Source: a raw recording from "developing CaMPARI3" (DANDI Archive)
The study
CaMPARI is a calcium sensor that violet light converts permanently from green to red while calcium is high. It also dims reversibly on binding calcium, the opposite sign to GCaMP. To develop CaMPARI3, the authors expressed CaMPARI1 and candidate variants in mice with viral vectors and compared them by two-photon imaging of living visual cortex.

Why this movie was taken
It is one of many recordings for that comparison. It shows CaMPARI1 variant 17 (retro-orbital PHP.N-capsid virus) in living mouse phpV17-3, 60 µm deep by the recording's name, at 950 nm, during visual stimulation whose type and timing are not stored. Left: fluorescence, darker when calcium rises. Right: same area, fall below each pixel's 85th percentile in this clip, in noise units (1 black, 22 white), so a calcium rise looks white. 150 frames, 0.4 s apart, 0–59.6 s; 12 raw frames averaged per frame, smoothed in time and space. A 172x172 px crop of 512x512, enlarged twofold; crop and excerpt were chosen using the authors' traces, not at random. Scale unknown; view may be rotated or mirrored. Motion and bleaching uncorrected; faint mottle is noise, and movement, bleaching, stray light or vessel shadows can also show.

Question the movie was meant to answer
Does fluorescence change during the recording, and if so where, when and in which direction?

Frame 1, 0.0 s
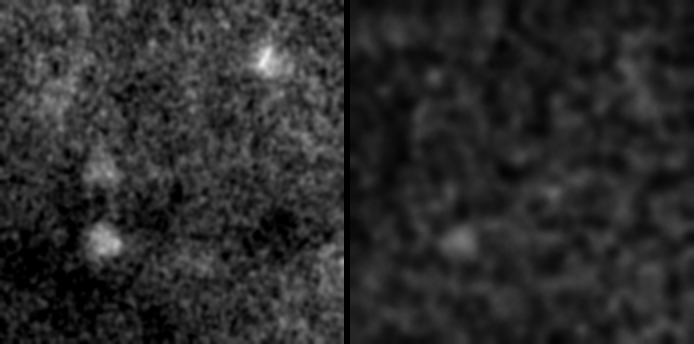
Cortical neurons near the brain surface are in a mostly quiet state as the clip opens, with at most one cell body carrying slightly raised calcium. At a nominal 60 µm, the plane probably lies in layer 1, where sparse interneurons sit among the fine axons and apical dendrites of deeper cells. The grainy haze between bodies is probably this neuropil, too fine to resolve here; the darkest patches could be vessels, their shadows or weakly expressing tissue.

When a neuron fires, calcium enters through voltage-gated channels and binds the sensor, which dims. Pumps and exchangers then clear the calcium, calcium leaves the sensor and fluorescence recovers. This reversible dimming, not the permanent violet-driven conversion, is what the recording tests during visual stimulation.

Three compact bodies, probably somata, stand out by their sensor content: a round one, a fainter neighbour and a distant one with a brighter streak. Resting brightness mixes expression with calcium, so it does not rank their activity. The round body already sits modestly below its own bright level, while the other two show no clear deficit. That fits a small calcium elevation, perhaps the tail of earlier firing, but slight movement could do the same, and one frame gives no direction of change.

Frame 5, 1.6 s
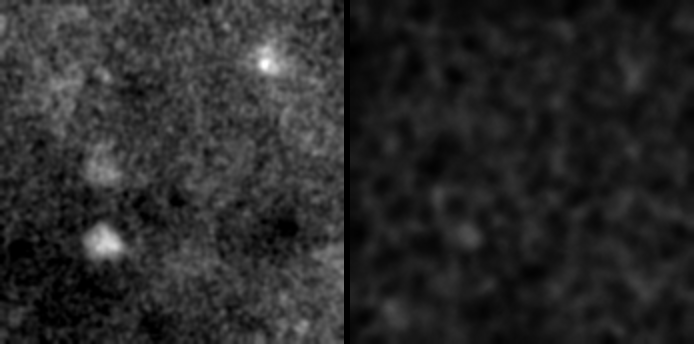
The round cell probably returns toward rest in the first 1.2 s, then holds steady to 1.6 s: its deficit fades from frame to frame while its body brightens. That is the direction expected if calcium is being pumped out and leaving the sensor, and it fits the earlier guess of a tail from previous firing. No cell shows a new calcium rise.

The surrounding neuropil brightens too, but its gain is only about a sixth of the soma's, so most of the recovery belongs to this cell. That still does not prove clearance: the cell's remaining deficit contracts toward one side of the soma, and the distant cell's bright streak becomes a compact spot, which suggests the tissue moved slightly in the plane or in depth. A faint deficit at the edge of the fainter neighbour comes and partly goes, near the level of the mottle, so it cannot be called activity.

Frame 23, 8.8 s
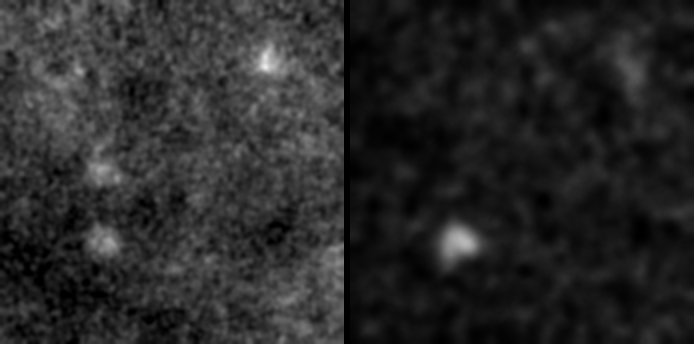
The round neuron now loads with calcium, the first clear response in the clip. Its soma begins to dim at about 2.8 s, has lost nearly a third of its brightness above the surrounding neuropil by 4.4 s, holds roughly that level to 7.6 s and dims further by 8.8 s. Calcium probably enters during a burst of spikes, then further firing replaces what pumps and exchangers remove; a stepwise rise followed by a plateau suggests repeated firing more than one brief event. Slow calcium release from the sensor could also prolong the plateau, but would not explain the later deepening.

The deficit fills most of the soma while the fainter neighbour only wavers and the neuropil stays near its earlier level, so general bleaching or a light change is unlikely. A focus shift affecting mainly this cell remains possible. The distant cell also dims, losing about a fifth of its brightness above the neuropil from about 5 to 8 s, most visibly along one flank. It could carry a weaker calcium rise, but its spot changes shape as it dims, so a focus shift is at least as likely. Without stimulus timing, the response cannot be called visually driven.

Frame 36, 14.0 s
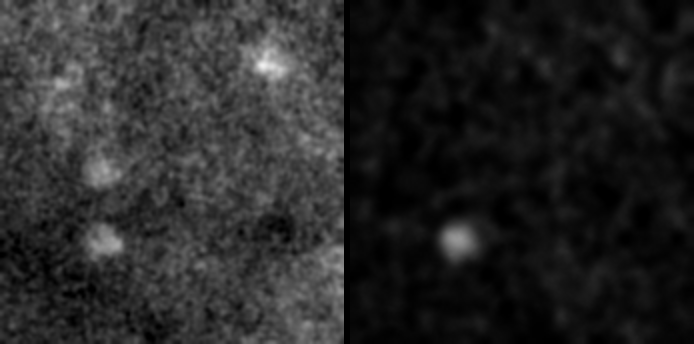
The round neuron reaches its calcium peak and then begins to clear the load. Its soma dims steadily from 8.8 s, almost merges with the surrounding neuropil around 11.2–12.4 s, when it keeps under a third of its earlier excess over the neuropil, then brightens so that by 14.0 s its deficit is smaller than at 8.8 s but not gone. Firing probably intensified on top of the earlier plateau, so calcium entry outran removal; once firing slowed, pumps and exchangers lowered calcium and the sensor released it. The decline over about 2 s mixes clearance with sensor unbinding, which is slow in CaMPARI1 [PMC6202339] and unknown for this variant, and the clip's temporal smoothing, so it cannot time the spikes.

This recovery argues against bleaching and permanent photoconversion. The deficit fills a compact soma while the fainter neighbour stays visible, making a focus shift less likely, though not excluded. The distant cell recovers slightly by 9.6 s, is dimmest again at 10.8–11.2 s and brightens alongside the round cell. The shared timing leaves a weaker calcium rise possible, but its body blurs and changes outline while dim, so a small focus shift could explain it as well.

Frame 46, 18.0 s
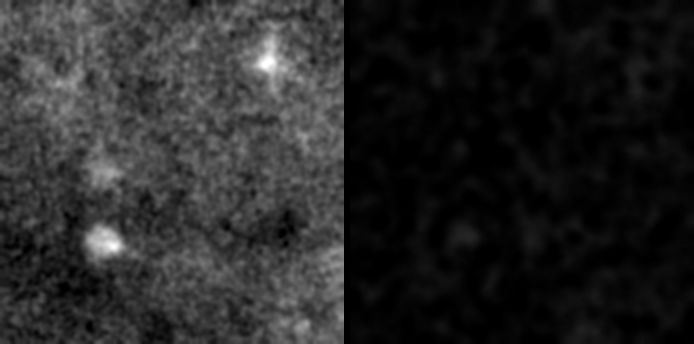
The round neuron clears most of its remaining calcium load and approaches rest. Its soma brightens quickly from 14.0 to 14.8 s, changes little until 16.0 s, then recovers further until its deficit nearly merges with the mottle at 18.0 s. Calcium extrusion and uptake into internal stores probably now outpace entry, freeing the sensor. The pause could reflect a few late spikes slowing the decline, or a small movement. Slow sensor unbinding may also stretch the tail.

The soma ends clearly brighter against its surroundings than at the first frame, and slightly brighter than at 1.6 s, which supports the earlier guess that the cell opened with calcium raised. Such a return shows that this dimming was reversible, with no sign of lasting sensor loss.

The surrounding neuropil gains about a tenth as much brightness, so little of the recovery is shared. The distant cell also brightens to about 17 s while its spot stretches into a streak, ending its own dip; slight movement or a focus change could explain this. The fainter neighbour shows no convincing response.

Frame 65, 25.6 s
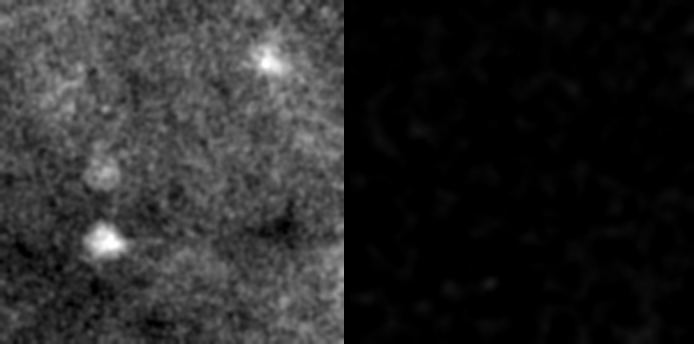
The round neuron settles into its brightest, probably quietest state so far, after one small dip. Its soma dims from 18.8 s, is lowest at 19.6 s, when it has lost nearly a fifth of its brightness above the neuropil, and regains its earlier level by 21.6 s; by 25.6 s the body is clearly brighter than at 18.0 s. A few spikes could have let in a little calcium that pumps and exchangers quickly removed. The dip is about a quarter of the earlier response, but too large for noise and much larger than the slight dimming of the neuropil at the same time. Movement could still explain it, since it is uneven across the soma.

The surrounding neuropil also reaches its lowest deficit at 25.6 s, so a little of the final brightening is shared. The fainter neighbour elongates around 20.4 s, then looks rounder and better outlined without a clear deficit, which suggests a slight focus shift, not firing. The distant cell shows no convincing calcium rise.

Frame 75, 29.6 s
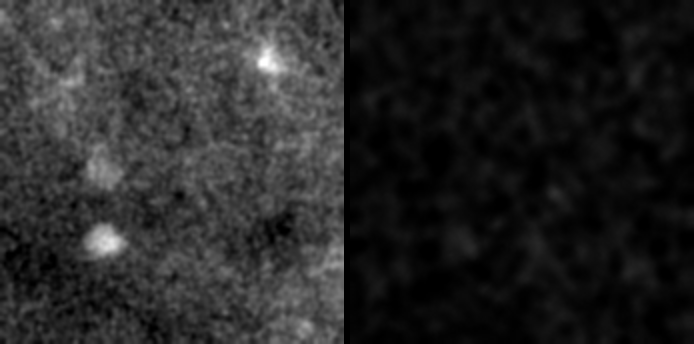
The round neuron dims briefly again, with nothing like its earlier response. Its soma loses about a fifth of its brightness above the neuropil between 25.6 and 27.2 s, regains about half of that by 28.8 s and is lower again at 29.6 s. The dip is more than a quarter of the size of the first response and too large for noise. The brighter distant cell hardly changes at 27.2 s, so a drop in light is also unlikely. A few spikes probably let in some calcium, or the cell slipped slightly out of focus; the deficit is strongest on one flank and the body looks rounder as it retracts, which keeps movement open. The fainter neighbour blurs, shows a bright point on its edge at 28.4–28.8 s, then blurs again without a clear deficit, which fits small focus changes.

The neuropil wavers, dimming by 26.8 s, recovering by 28.4 s and dimming across the field at 29.6 s. Shared input to many axons and dendrites could raise calcium this broadly, but so could movement or a change in light. The round soma's second dip is therefore partly shared. The distant cell stays quiet.

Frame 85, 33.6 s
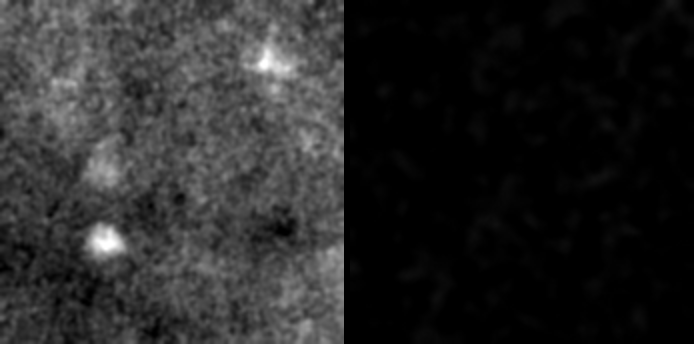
The round neuron returns to rest and no cell shows a new calcium rise. Its soma brightens gradually from 29.6 to 33.6 s, still with a faint deficit at 30.4 s, and ends close to its level at 25.6 s. A small calcium load has probably been cleared, though a return to focus would look similar. The surrounding neuropil recovers too: its faint deficit persists to about 31.6 s, drops by 32.4 s and is almost gone at 33.6 s.

Because the neuropil brightens as well, part of the soma's gain is shared, but most is in excess of its surroundings. Quieter input to many axons and dendrites could lower neuropil calcium, but a slight change in light or focus would look the same.

The fainter neighbour shows small bright points at 30.4–30.8 s, then becomes smoother, and by 33.6 s a short extension, perhaps the base of a process, is clearer on its far side from the round neuron. The distant cell's bright spot also broadens. Both changes, without a deficit, fit slight movement better than firing.

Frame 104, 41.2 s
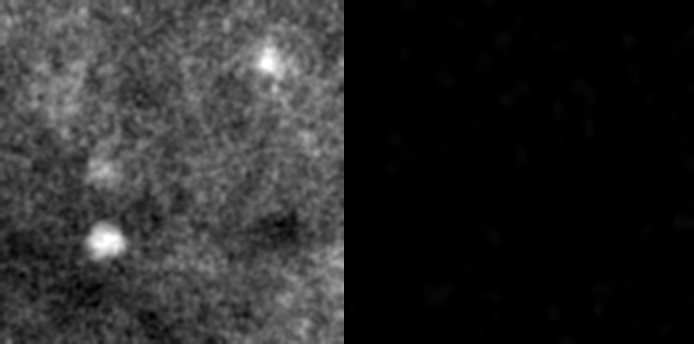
The round neuron stays near rest between 33.6 and 41.2 s. Its soma keeps a bright body, with only a shallow dip of about a tenth of its excess over the neuropil near 38.8 s, so any calcium entering with isolated spikes is small or too brief for this sensor to report clearly here.

The surrounding neuropil is nearly free of deficit at 36.0 s, dims by a few percent across the whole field at 37.6 s, then recovers through 38.8 s and is almost clear by 40.0–41.2 s. Shared input to many axons and dendrites could do this, but a brief change in light or focus is at least as likely, because the dimming has no local source. Bleaching should deepen the deficit with time, so its near absence this late means bleaching is not dominating the signal.

The fainter neighbour looks smaller and dims with the field around 37.6–38 s, by slightly more than its surroundings, and recovers by 39.2 s; the distant cell loses its side extension and dims too. Neither deficit stands out from the field, so slight movement explains them at least as well as firing.

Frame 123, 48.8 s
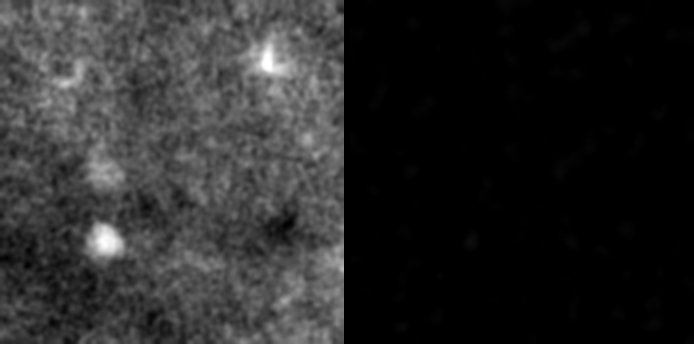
The round neuron stays mostly near rest but dims briefly twice. Its soma loses about a fifth of its excess over the neuropil by 42.4–42.8 s, regains more than half of that by 44.0 s, dims again to about the same level at 45.2–45.6 s and is brighter by 46.4 s. Both dips are several times smaller than the clip's large response, yet exceed the mottle. The first leaves the fainter neighbour and the distant cell unchanged, so a light change cannot explain it. A few spikes could have let in calcium that was quickly removed; a small shift remains possible, since neither deficit fills the soma evenly.

The second dip comes with a slight dimming of the neuropil at about 45 s, in which the fainter neighbour also falls. Shared input, movement or a change in light could each do this. The field then brightens again, with no progressive bleaching.

The fainter neighbour's extension sharpens and blurs, and the distant cell spreads into a branched streak. Beyond the fainter neighbour, a thin curved structure, perhaps a neurite, is partly visible at 46.4 s and clearer at 48.8 s. These changing outlines fit small focus shifts better than firing.

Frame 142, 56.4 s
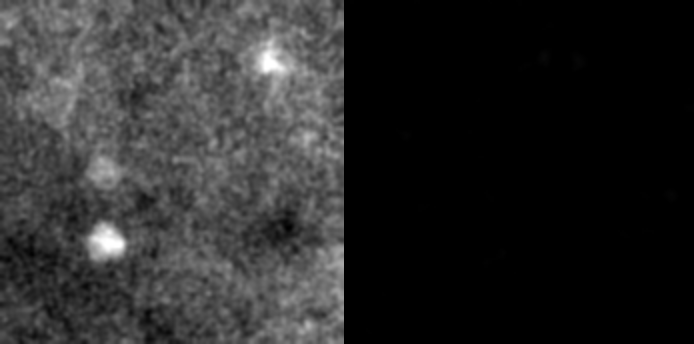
The round neuron stays near rest apart from another small dip. Its soma brightens to 51.2 s, loses about a sixth of its excess over the neuropil by 53.2–53.6 s and is bright again by 56.4 s. A few spikes could have raised calcium briefly, but the whole field dims slightly at the same time, so part is shared. The soma's deficit hardly shows against its bright level because fluorescence has risen through the clip. About 38 s have now gone by since the one large response ended, without a second of that size.

The neuropil's wavering now looks loosely rhythmic: it has been brighter near 18, 26, 36, 43–44 and 51 s and dimmer in between, about every 8 s. A repeating visual stimulus could do this, through shared calcium entry in axons and dendrites or through stray light from the screen; the movie cannot separate these. The field stays at or above its bright level late in the clip, which again argues against dominant bleaching.

The fainter neighbour's short extension comes and goes and is lost by 56.4 s, while the possible neurite beyond it fades and returns as a longer, fainter line. Both fit small focus shifts better than firing.

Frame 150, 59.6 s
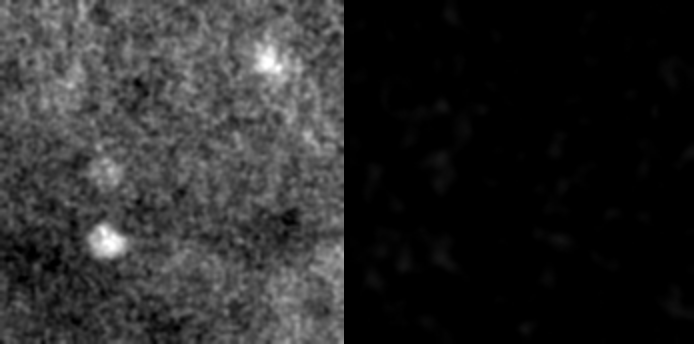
The round neuron ends the clip near rest, without a second large calcium response. Its soma is at its brightest near 57.6 s, then dims slightly at 59.2–59.6 s. By 59.6 s, weak deficits touch one flank of this soma and the same flank of the fainter neighbour, but similar patches are scattered through the neuropil, which as a whole has dimmed by about 2% since 58 s. This continues the field's slow wavering, so shared input, movement or light could cause it; weaker smoothing at the clip's end coarsens the grain but does not explain the lower mean. The neighbour's short extension returns by 57.6 s and shrinks to a faint point, again without a convincing response, and the distant cell stays quiet.

Over the minute, the one large event is the round neuron's dimming from about 3 s, deepest near 11–12 s and mostly recovered by 18 s. That direction and reversal fit calcium binding and release by the sensor, probably during a bout of firing. Several later dips, each about a quarter to two fifths as large, may be weaker firing or small shifts. A single large event cannot show whether vision drove it.

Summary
Cortical neurons fire, calcium enters through voltage-gated channels and binds CaMPARI1 variant 17, and the sensor dims. Pumps, exchangers and internal stores then lower calcium, and fluorescence recovers. Three sensor-filled bodies, probably somata, sit in fine neuropil, probably in layer 1.

Only the round neuron clearly responded. It opened with a small deficit, perhaps a tail of earlier firing, which eased by 1.2 s. Its soma dimmed from about 2.8 to 4.4 s, held that level to 7.6 s, then dimmed further to a trough near 11.2–12.4 s, losing about 70% of its excess over the neuropil. It was recovering by 14.0 s and near rest by 18.0 s. A long bout of firing that intensified partway through probably explains this. Smaller dips followed near 19.6, 27.2, 42.5, 45.2 and 53.4 s, each a quarter to two fifths of the first; they exceed the mottle, but small shifts could cause them. The distant cell lost about a fifth of its excess brightness between 5 and 12 s while changing outline, so a weak calcium rise and a focus shift are both possible. The fainter neighbour gave no convincing response. The neuropil wavered with a period of about 8 s and became brighter overall, so bleaching did not dominate.

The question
Yes, fluorescence changes: it falls and then recovers in the round soma, the direction expected for a calcium rise with this sensor. The fall runs from about 3 s to 11–12 s, with recovery mostly complete by 18 s. The compact deficit at 14.0 s, against dimly changing neighbours, shows where; the bright soma at 25.6 and 41.2 s shows reversal. Field-wide changes are a few percent and may reflect light, focus or shared input.

The movie answers where, when and which direction clearly for this cell, but only partly for the rest. It cannot show whether vision drove the event, and one large event in a chosen crop cannot rate the variant.

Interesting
1. The round neuron's dimming has two falls, ending near 4.4 and 12 s, about as far apart as the field's 8 s rhythm. Two other recordings of this study, from another mouse and from another depth in this one, show the same rhythm at the same point of the cycle counted from the start of recording, and an earlier comparison used 4 s gratings with 4 or 8 s of gray [PMC9871923]. The wavering is therefore probably locked to the stimulus, through neuropil calcium or screen light. I am fairly sure of the rhythm but unsure whether each fall answers one stimulus. Stimulus times, a dark-screen control and electrical recording would test it.

2. The round neuron responds while its fainter neighbour does not. They may receive different inputs or be different cell types, or the neighbour may be too dim, out of focus or not a soma. The difference is clear here, but its meaning is uncertain. Repeated, timed stimuli with stacks in depth and cell-type labels would test it.

3. The round soma ends about a third brighter, relative to its surroundings, than just before its response, while the other two bodies gain little. Falling resting calcium in this cell or slow focus drift could do this; a general change in light or sensor photophysics fits less well. The neuropil's own rise could be any of these. I am fairly sure of the trend, with low confidence in calcium as its cause. A calcium-insensitive reference fluorophore and focus correction would test this.

